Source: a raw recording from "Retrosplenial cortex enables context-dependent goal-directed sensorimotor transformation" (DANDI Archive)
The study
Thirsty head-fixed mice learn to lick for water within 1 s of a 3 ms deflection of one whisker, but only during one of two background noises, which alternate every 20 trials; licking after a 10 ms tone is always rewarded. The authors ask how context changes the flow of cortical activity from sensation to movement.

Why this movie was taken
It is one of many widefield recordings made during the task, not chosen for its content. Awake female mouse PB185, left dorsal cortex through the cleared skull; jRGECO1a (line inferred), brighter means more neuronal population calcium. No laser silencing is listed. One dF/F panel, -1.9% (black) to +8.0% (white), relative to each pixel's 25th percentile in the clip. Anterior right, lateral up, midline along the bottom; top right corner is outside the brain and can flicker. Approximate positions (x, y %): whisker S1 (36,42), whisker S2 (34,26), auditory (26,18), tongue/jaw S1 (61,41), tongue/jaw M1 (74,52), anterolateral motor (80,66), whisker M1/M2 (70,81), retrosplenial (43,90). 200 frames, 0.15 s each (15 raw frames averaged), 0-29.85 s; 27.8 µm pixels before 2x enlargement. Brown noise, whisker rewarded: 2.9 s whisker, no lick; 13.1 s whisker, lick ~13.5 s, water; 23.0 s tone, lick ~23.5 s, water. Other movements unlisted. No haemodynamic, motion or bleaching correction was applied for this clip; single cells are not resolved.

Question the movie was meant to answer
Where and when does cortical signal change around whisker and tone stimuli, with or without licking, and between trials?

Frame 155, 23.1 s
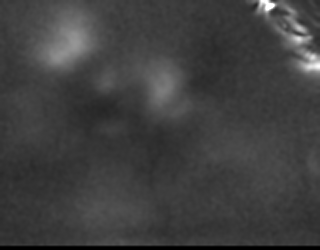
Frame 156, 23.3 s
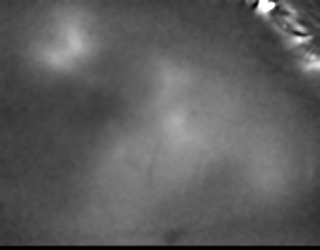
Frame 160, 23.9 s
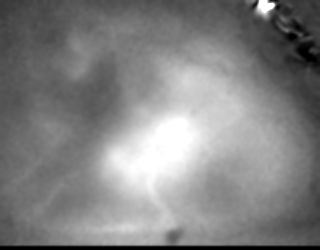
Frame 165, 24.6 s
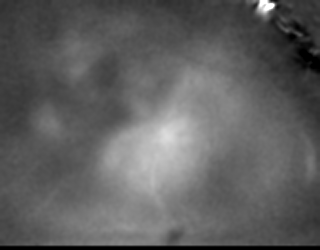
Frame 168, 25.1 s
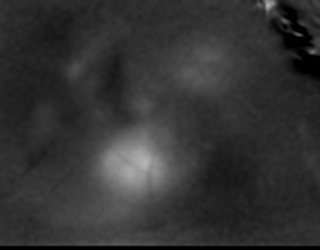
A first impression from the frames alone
One round posterolateral territory seems to switch as a unit between active and silent states with similar borders. Seen: probable visual cortex is a raised, round-fronted patch at 0.8, 5.1 and 27.2 s. Nearly the same territory is a sharp-edged low at 21.3 s, with similar lows at 12.3 and 28.9 s, while its neighbours keep their own activity. Known: local off-periods can occur in awake rodents, and blood changes are usually slower and less sharply bounded. Inference: the borders may follow an anatomical area, so a whole visual area may switch together in a waking, task-engaged mouse, instead of a silence wandering freely across cortex. The area identity is not mapped here.

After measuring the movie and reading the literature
Visual cortex patch brightens and dims in place
A patch at the back of the mouse cortex, probably visual cortex, brightens and dims repeatedly in roughly the same place, but many dark spells fill only part of it or spill past its edge, as ordinary graded area activity would, so there is no good evidence for an on/off switch.

The evidence against a switch comes first. Of 8 dark spells tested one by one in the main clip, only 2 both stay inside the bright territory and cover most of it; 3 fill about half of it and 3 spill beyond it. The fastest fall, at 27.45 s, is one that crosses the border. Surrogate movies with the same spatial and temporal covariance but no switching give the same overlap of high and low maps in 4 of 4 calcium clips, and at least as many fully dark frames.

What is seen is simpler. A patch behind whisker cortex, probably visual cortex by position, brightens (14 detected episodes) and dims (5 detected, plus 2 missed by the filter) in about the same place. Average high and low maps overlap with Dice 0.84, and 0.85-0.87 across halves of the clip. The other 3 ordinary calcium clips repeat it, with Dice 0.92-0.96, so this holds for 4 clips from 3 mice and no wider group. The one tdTomato clip shows no local patch, but its overlap score (0.88) is high too; only its shape, weakness and vessel-like layout separate it.

The signal is mostly graded: one Gaussian is enough in 4 of 4 filtered clips but only 3 of 4 unfiltered ones, the exception being this mouse's other session. The unfiltered test detected simulated switching in 67-100% of runs, the filtered one in 33-100%.

Could processing have made it? Averaging 15 raw frames and slow indicator decay can blur switching into grades. Clipping at -1.9% flattens the deepest hole at 21 s and can make its floor look uniform and its edge crisp. Subtracting the 25th percentile shifts what counts as low. A 30 s excerpt holds few independent spells. None creates the patch, which appears in unsubtracted dF/F; uncorrected blood signals could add to it.

My reading, at about 80%, is graded ongoing activity of visual cortex. Cause, area identity and spiking are untested: there is no pupil, retinotopic map or electrode record here. The passages I read of the source paper do not report it. The nearest paper opened, LocaNMF, already gives localised area components whose activity is allowed both signs. What is left as new is the direct comparison of dark and bright borders, which linear covariance explains.

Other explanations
1. Bistable area-wide off-periods. For: falls of 2.4-3.0% in one 0.15 s frame; rounded deep holes; two-state fit favoured in the unfiltered signal of PB185's second session. Against: surrogates without switching give the same overlap and at least as many full lows; 6 of 8 tested main-clip lows are partial or spill over; one-Gaussian fit in 3 of 4 clips. Slow indicator decay weakens the test (33-95% power at 0.8 s). No spikes, EEG or pupil. About 8%.
2. Blood volume or movement as main cause. For: uncorrected clip, visible vessels, and the tdTomato clip also has a high Dice (0.88). Against: falls within 0.15 s, patch not vessel-shaped, no local patch in tdTomato, whose seed SD is 0.39% against 0.90-1.31%. One control clip from another mouse only. About 7%.
3. Unlisted saccades, blinks, light or licking drive highs and lows. Compatible with the main explanation, untestable here; frame 96 follows a rewarded lick.
4. Display, averaging or median subtraction. Lows exist in unsubtracted dF/F. About 3%; see the full report for what these steps can still distort.

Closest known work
Nearest: PMC7179949 (LocaNMF; opened by passages): widefield calcium video, including a Thy1-jRGECO1a mouse, is decomposed into non-negative localised area components (including primary visual cortex) with signed time courses, reproducible across sessions. Same: one spatial footprint serves rises and falls. Different: atlas-initialised, haemodynamic-corrected, does not test edges of lows against highs. Left as new: only the direct comparison of high and low borders, which linear surrogates reproduce.
PMC6510533 (opened by passages): ongoing voltage and calcium fluctuations in mapped visual areas of task-performing mice; asks about bilateral symmetry.
PMC12894671 (opened by passages): voltage imaging, V1-wide depolarisation then hyperpolarisation at 5 Hz with retrosplenial co-occurrence; faster, not a calcium low.
PMC7927916 (opened by passages): On-Off spiking phases in macaque V1/V4 coordinated by retinotopy; spikes, within-area scale.
PMC10015011 (opened by passages): local waves in awake mouse voltage imaging; waves and not areas.
PMC5328594 (opened by passages): spike-triggered regional maps in anaesthetised and awake mice; no edge test.
PMC12632314 (not opened; search opening only): induced local ON/OFF periods in awake mice; optogenetic.

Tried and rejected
Edge-density correlation against shifts: above all shifts in main, PB187 and PB188, above only the 95th percentile in PB185's second session, below it in the laser movie, but above all shifts in tdTomato too, so not specific. First principal component share within the territory: above the median of shifted masks in all calcium clips but exceeded by some in 2 of 4. Low/high seed map correlation: high in tdTomato too (0.94). Two-state fit is favoured in tdTomato. Equal durations of highs and lows, used in my first draft, hold in 2 of 4 clips only, so dropped. A check failed after one movie and was rerun as a check. Last search refused.

